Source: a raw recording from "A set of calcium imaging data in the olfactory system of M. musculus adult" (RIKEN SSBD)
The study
In vivo two-photon GCaMP imaging of the adult mouse olfactory system (sensory neurons, their axon terminals in glomeruli, mitral/tufted cells), comparing activity during nasal airflow and during odors at several dilutions.

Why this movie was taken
It is one recording of a series with guaiacol or acetophenone under periodic or continuous airflow, and was not chosen for what it shows. Here: guaiacol 1:1000 with periodic airflow, one artificial sniff per 0.6 s (inferred). The structures are inferred to be mitral/tufted dendrites in glomeruli; GCaMP variant not recorded. Both panels show the same 509 x 24 µm strip, 0.66 µm per pixel. Top, gray: fluorescence, fixed contrast, lightly smoothed. Bottom: dF/F against the mean of 47-52 s: black no change, red +30%, yellow +80%, white +150% or more, blue -25%, cyan -50%. 207 frames, 0.106 s apart, each the mean of 3 scans, cover 47.0-68.8 s of a 76 s recording. Stimulus times are not recorded; odor onset near 54 s is inferred from sampled trials of the series. The 4 µm blur hides fine detail; detector offset, motion and bleaching are uncorrected.

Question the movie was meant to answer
Does calcium signal along this strip change with the sniff cycle or the odor and, if so, where, when and in which direction?

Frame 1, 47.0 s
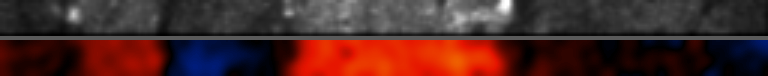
The strip probably crosses several olfactory bulb glomeruli, where sensory axons sharing one odorant receptor excite the apical dendritic tufts of mitral and tufted cells. GCaMP reports calcium in those tufts, which enters through glutamate receptors and voltage-gated channels as the cells depolarize and spike. Periglomerular and short-axon cells shape the output by inhibition within and between glomeruli. Sensory neurons can also respond to airflow itself, partly through mechanosensitivity; earlier rodent work found airflow responses in the sensory axons of about half of glomeruli [reviewed in PMC13116878]. Each artificial sniff, about every 0.6 s, may therefore drive some glomeruli before any odor arrives. The experiment asks whether guaiacol, inferred to start near 54 s, adds to, replaces or suppresses that rhythm.

At this moment, before odor, the tufts are already unequally active. A central domain about 145 µm wide, one large glomerulus or two adjoining ones, stands about a third above its own pre-odor mean, and a smaller domain of about 55 µm is up by nearly 20%. The territory between them is slightly below its mean, and the neighboring tissue on the far side of the central domain is near baseline. Sharp borders, and opposite signs in neighbors, argue for glomerulus-specific activity over whole-field motion. This is probably one phase of sniff-driven activity, with the intervening glomerulus inhibited or differently phased, but spontaneous bursting would look the same in a single frame.

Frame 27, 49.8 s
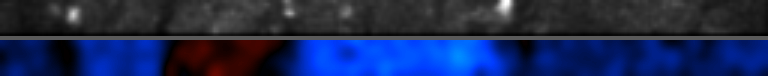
The tufts are cycling in step with a rhythm of about 0.6 s, before any odor is expected. The central domain falls from about a third above its mean to a third below by 47.4 s, regains its first level at 47.6, 48.2 and 48.8 s, and is low again now. Airflow very probably drives it: in companion recordings of this strip under continuous airflow, the 0.6 s rhythm is essentially absent before odor, so spontaneous bursting is a poor explanation. No airflow trace confirms the exact phase.

Glomeruli keep different phases. The smaller domain largely follows the central one, whereas the intervening territory hardly cycles and sits near or slightly above its mean when both are low. The neighboring tissue beyond the central domain is still up about 15% at 48.4 s while the center is already near its mean. That favors differing phase over sustained inhibition. Differing sensory input latency or periglomerular inhibition could set it. Troughs below the mean are the low part of this cycle, not necessarily suppression.

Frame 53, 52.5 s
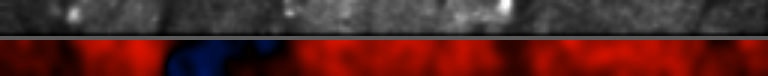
The tufts keep cycling with the airflow before odor, and glomeruli take their turns in a repeatable order, visible within a single sniff. All the cycling units are low at 51.0 s. At 51.1 s the central domain is already up about 15% while the smaller domain and the neighbor beyond the center are still below their means. At 51.2 s the center (about +33%) and the smaller domain (+23%) are near their peaks, and at 51.3 s the neighbor peaks (+19%) as the center falls. Then all sink together by 51.6 s.

Across the cycles so far the smaller domain trails the center by about 0.05 s and the neighbor by about 0.1 s. The edge glomerulus, cut off by the end of the strip beyond that neighbor, cycles too, closer to the center's phase, so the tissue beyond the center holds two units with different timing. Input latency or local inhibition could set these lags.

The intervening territory is only weakly locked, with roughly a sixth of the center's amplitude and occasional larger rises near 50.3 and 50.8 s. It probably receives weak airflow drive or variable local inhibition. Response amplitude shows no clear trend.

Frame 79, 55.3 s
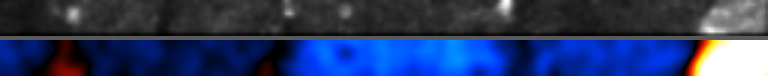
Guaiacol has probably reached the epithelium with the sniff near 54.5 s, and glomeruli are recruited in sequence. Until then the tufts only repeat the airflow cycle. The edge glomerulus leaps from slightly below its mean to over 100% within 0.1 s at 54.6 s. The intervening glomerulus reaches about 105% at 54.7 s, and the smaller domain about 45% at 54.9 s, twice its airflow peak. Their sensory neurons probably carry guaiacol-sensitive receptors, so glutamate release strongly depolarizes the tufts. The intervening territory's weak airflow drive therefore did not mean weak odor input.

Kinetics differ. The intervening response is over by 55.1-55.3 s, so it is brief, shortened by local inhibition or falling input. The edge glomerulus stays near or above 150% throughout, peaking at roughly 220% as judged from its fluorescence, which suggests sustained firing.

The central domain keeps a normal airflow peak, about +30% at 54.7 s, before falling to about -30%, an ordinary trough. Its neighbor, between it and the edge glomerulus, instead loses its expected rise: it reaches only about -2%, against +12 to +20% in earlier sniffs. The odor thus probably suppresses that glomerulus from the first odor sniff, by lateral inhibition or reduced sensory input.

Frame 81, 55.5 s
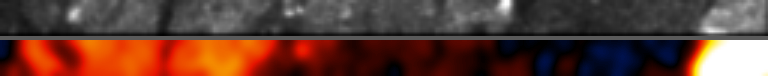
The next artificial sniff arrives now, driving a second burst of calcium entry into the tufts. The intervening glomerulus climbs from slightly below its mean to about 20% above at 55.4 s and 45% at 55.5 s. Coming about 0.7 s after its first burst, this shows that its guaiacol response is renewed with the sniff but already less than half as large.

The smaller domain rises to about 40%, twice its airflow peaks, and a unit at the strip's other end, beyond the smaller domain, goes from below its mean to about 25%, against airflow peaks of about 10%. Both therefore probably receive odor input, the latter recruited only by this second sniff. The central domain swings from about 30% down to about 9% up within 0.1 s, then stops, well short of its usual +30%. Its airflow drive survives, but this sniff is partly suppressed.

The center's neighbor recovers later and only to its mean, so its suppression continues. The smaller and intervening domains are still rising after the center has stopped, so the center keeps its lead. The edge glomerulus stays near or above 150%.

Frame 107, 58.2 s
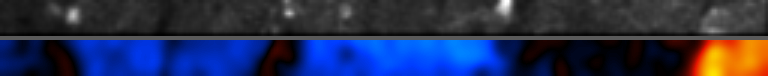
Glomeruli adapt to guaiacol at different rates while every sniff keeps driving them. The edge glomerulus bursts with each of the four sniffs since 55.8 s, far above its airflow peaks, and falls to about 50-80% between them. Those dips, including about 55% now, are sniff troughs; peaks and troughs decline only slightly. Its elevated troughs mean calcium, and probably firing, does not settle between sniffs.

The smaller domain's peaks drop from about 40% to 20%, its pre-odor airflow level, within three sniffs. The intervening glomerulus falls from about 45% to 25% and then holds, and the unit beyond the smaller domain keeps reaching nearly 30%. Such selective declines point to sensory adaptation or presynaptic inhibition of particular sensory axons rather than bleaching or falling odor, which should affect the edge as well.

The central domain regains its full airflow peaks, 31-38%, from 56.0 s, so its suppression lasted about one sniff. Its neighbor stays damped: it cycles about half as strongly as before odor, and peaks about 0.2 s after the center instead of 0.1 s. A narrow structure at the border of the center and the intervening glomerulus, perhaps one dendrite or a juxtaglomerular cell, grows from about +20% to nearly +40%. The center still leads and the smaller and intervening glomeruli follow by about 0.1 s.

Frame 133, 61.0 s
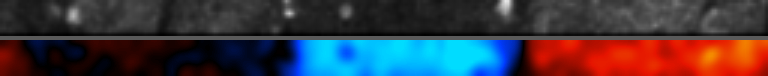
Guaiacol drive probably ends near 60.4 s, and glomeruli on either side of one border are then driven apart. The edge glomerulus bursts with every sniff up to 60.2 s, the tenth since odor arrived, then falls to about 30% and reaches only about 40% on the next sniff. The intervening glomerulus and the unit beyond the smaller domain give their last odor-sized bursts on the same sniff. In companion trials with continuous airflow, odor-driven bursts stop at about this time too.

The central tufts, which were still peaking near +37% at 60.1 s, miss the next sniff altogether: they slide through their usual trough of about -30% at 60.5 s and reach about -45% now. The sniff itself arrived, because the smaller domain rises to about +8% and the center's neighbor to about +27%, higher than its airflow peaks. Landmarks stay in place, arguing against motion.

This looks like an odor-offset effect. Inhibition released or unbalanced at offset could silence the central tufts, and a small class of juxtaglomerular neurons is known to be excited when odor ends [PMC3578271]. Weakened sensory input would look the same. The neighbor, damped during odor, may be released from inhibition or rebound.

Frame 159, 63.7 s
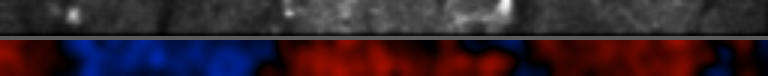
The central tufts recover sniff by sniff from their silence. They bottom at about -47% at 61.2 s, answer the 61.4 s sniff only by rising to about -24%, then peak at about +14% at 62.0 s, +23% at 62.7 s and +30% at 63.2 s. The depression therefore lasts about 1.5 s, one missed and one weak sniff, and the low at 62.3 s is an ordinary trough again. Inhibition that wears off after the odor is a plausible cause; depressed sensory input that recovers would look the same.

An airflow pause is ruled out, because the edge glomerulus bursts to about 125% at 61.5 s while the center is low. It too had nearly failed on the sniff before, so both may share a brief post-odor inhibition. Its bursts then shrink with each sniff, to about 90, 55 and 25%, and it is near its mean by 63.6 s, as if lingering odor or receptor activity were decaying over about a second.

The center's neighbor stays raised, cycling between about +2 and +25%, and keeps this up whether the center is silent or recovered. Its rise is therefore sniff-locked drive on a lasting elevation, not simply release from the center. The intervening glomerulus has lost its odor bursts and sits about 5-15% low, while the smaller domain cycles mostly below its mean.

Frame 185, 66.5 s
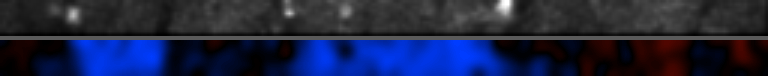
The tufts return to their airflow rhythm, but not uniformly. The center again leads each sniff, reaching about +30 to +40%, with troughs of about -30% close to its pre-odor ones, so its silence after the odor was fully reversible. Its neighbor follows about 0.1 s later and loses its lasting elevation near 65.5 s, when its troughs fall below the mean again, so whatever raised it wore off over about five seconds.

The edge glomerulus first looks finished: its sniff peaks shrink to about 8% at 65.1 s. It then bursts to about 34% at 65.6 s and 38% at 66.3 s, above its pre-odor airflow peaks of about 20%. A regrowth after near silence is hard to explain by simple washout of odor; rebound excitability or recovery of sensory neurons from adaptation could produce it.

The smaller domain does not recover. It still cycles in time with the sniffs, but between about -4 and -29%, with roughly half its pre-odor amplitude, and it is slowly sinking. The intervening glomerulus, a separate unit, stays between its mean and about -10%, and the unit at the strip's end cycles slightly more strongly than before odor. Sensory adaptation or lingering presynaptic inhibition could keep the smaller domain low; the center's recovered peaks argue against uniform bleaching.

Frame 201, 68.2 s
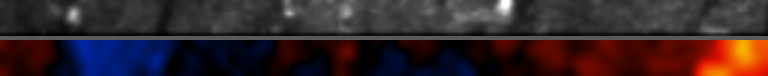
The central tufts have regained full airflow drive: they jump from about 30% below their mean at 67.7 s to about 40% above it at 68.0 s, at least as strong as before odor, after similar surges at 66.8 and 67.4 s. All cycling units except the edge glomerulus are at or below their means at 67.8 s, the center leads the next rise, and its neighbor follows about 0.1 s later and stays slightly up as the center falls. The order of airflow responses thus survived the odor.

The edge glomerulus bursts with every sniff and grows: about 43% at 66.9 s, 49% at 67.4 s and 70% at 68.1 s, while returning close to its mean in between. The drive is therefore sniff-gated and its gain is rising. Residual guaiacol should fade rather than grow, so recovery from adaptation, rebound excitability or weakening inhibition are better candidates, though a late change in odor or airflow cannot be excluded.

The smaller domain stays about 7 to 29% below its mean throughout yet follows each sniff, so its tufts are still reached by airflow input but remain depressed, probably adapted or inhibited.

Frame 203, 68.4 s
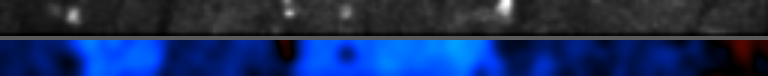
The tufts enter the quiet part of the sniff cycle, as calcium is cleared faster than sensory input replenishes it. The central domain, already back at its mean at 68.2 s, drops about 20% below it within 0.1 s and to about -30% by 68.4 s, its usual trough. Its neighbor, still about 10% up at the start, reaches its mean and then slips about 10% below it, so the center again falls first. Near-uniform lows at 66.6, 67.2, 67.8 and 68.4 s repeat every 0.6 s. Bright landmarks keep their places, arguing against lost focus.

The edge glomerulus falls from about 50% to less than 20%, then nearly to its mean. Its burst was therefore brief, unlike the elevation it held between sniffs during odor, which makes sustained guaiacol drive less likely, though a sniff-locked residue or rebound remains possible. The smaller domain still dips with the others, from about -11 to -29%, so it is lowered but not disconnected from airflow.

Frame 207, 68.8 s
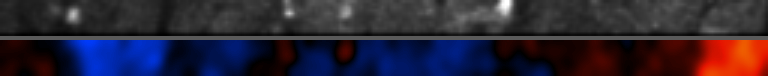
The next artificial sniff drives another burst, and this cycle shows the order of recruitment directly. The central tufts jump from about -30% to +16% at 68.5 s and +43% at 68.6 s, then fall to about -7% now. The unit at the strip's end peaks near +15% at 68.6 s, and the center's neighbor only reaches about +7% at 68.7 s, as the center falls. The center's previous surge came just after 67.8 s, so this one fits a 0.6 s cycle. Fast calcium entry and clearance would produce it, with the lags probably set by sensory input latency or local inhibition.

The edge glomerulus bursts again, from near its mean to about +65% at 68.7 s, and is still near +37% now. This makes another large burst on consecutive sniffs, which favors sniff-gated drive with raised excitability, or residual guaiacol, over random bursting.

The smaller domain rises only to about -8% before sinking again: still coupled to airflow, but not recovered.

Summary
In mitral/tufted dendrites, inferred to be in glomeruli, GCaMP follows calcium driven by sensory input and shaped by local inhibition. From 47 to 54.5 s, before odor, the tufts cycle every 0.60 s. The central domain swings from about +35% to -32% and leads: the smaller domain follows by about 0.05 s and the center's neighbor by 0.1 s. From 54.6 s ten odor-sized sniff responses follow. The edge glomerulus passes +150% each time (peak about +220%, estimated from the fluorescence panel). The intervening glomerulus reaches about +105% once and then 15-45%, the smaller domain doubles its peaks for two sniffs, and a unit at the strip's other end rises to nearly +30%. The center's neighbor is damped and delayed, while the center loses most of only one sniff. As odor drive ends near 60.4 s, the center falls silent, reaching about -47%, and recovers from 62.0 s. The neighbor stays raised until about 65.5 s. The edge response decays by 63.6 s, then regrows from 65.6 s.

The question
Yes, for both. Signal changes with the sniff cycle in most units, only weakly in the intervening one. Airflow very probably drives this: the rhythm is essentially absent before odor in companion trials with continuous airflow. Odor raises the edge, intervening, smaller and far-end units and lowers the neighbor from the first odor sniff. The center changes mainly after odor, downward. A second guaiacol trial repeats these effects, including the central silence and the edge's late regrowth, about 0.25 s later. Stimulus times and a blank trial are still missing, so odor onset and offset remain inferred. The dF/F values are underestimates because the detector offset is not subtracted.

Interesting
1. The central silence begins as the odor drive ends, while its neighbor rises to about +27%. Both repeat in the second trial, so the event is secure; its cause is not. Post-odor inhibition or depressed sensory input are candidates, and the smaller domain's and neighbor's rises show that the sniff arrived. Under continuous airflow the same guaiacol dilution drives the center beyond +150% with each pulse, yet with periodic airflow it barely raises the center's peaks. The center therefore probably does receive guaiacol input, masked or counteracted when airflow already drives it. Imaging sensory terminals alongside tufts, with and without local GABA blockade, would separate these.

2. The edge glomerulus regrows from about 8% at 65.1 s to about 35-70% with each sniff from 65.6 s, above its pre-odor peaks of about 20%. It repeats in the second trial, so I am fairly confident it is real. Growth after near silence argues against simple washout; recovery from adaptation or raised excitability are better candidates. Longer recordings with odor-concentration monitoring, plus blank trials, would test it.

3. The smaller domain cycles about 7-29% below its mean at the end, at about half its pre-odor amplitude, while the center recovers. Bleaching is unlikely: its starting brightness is nearly the same in the second trial, which then shows the same loss. Adaptation is plausible, since habituation to a 30 s odor in other mice was traced largely to reduced peripheral input [PMC4585128], but presynaptic inhibition remains possible. GABA-B blockade with imaging of its sensory axons would help.

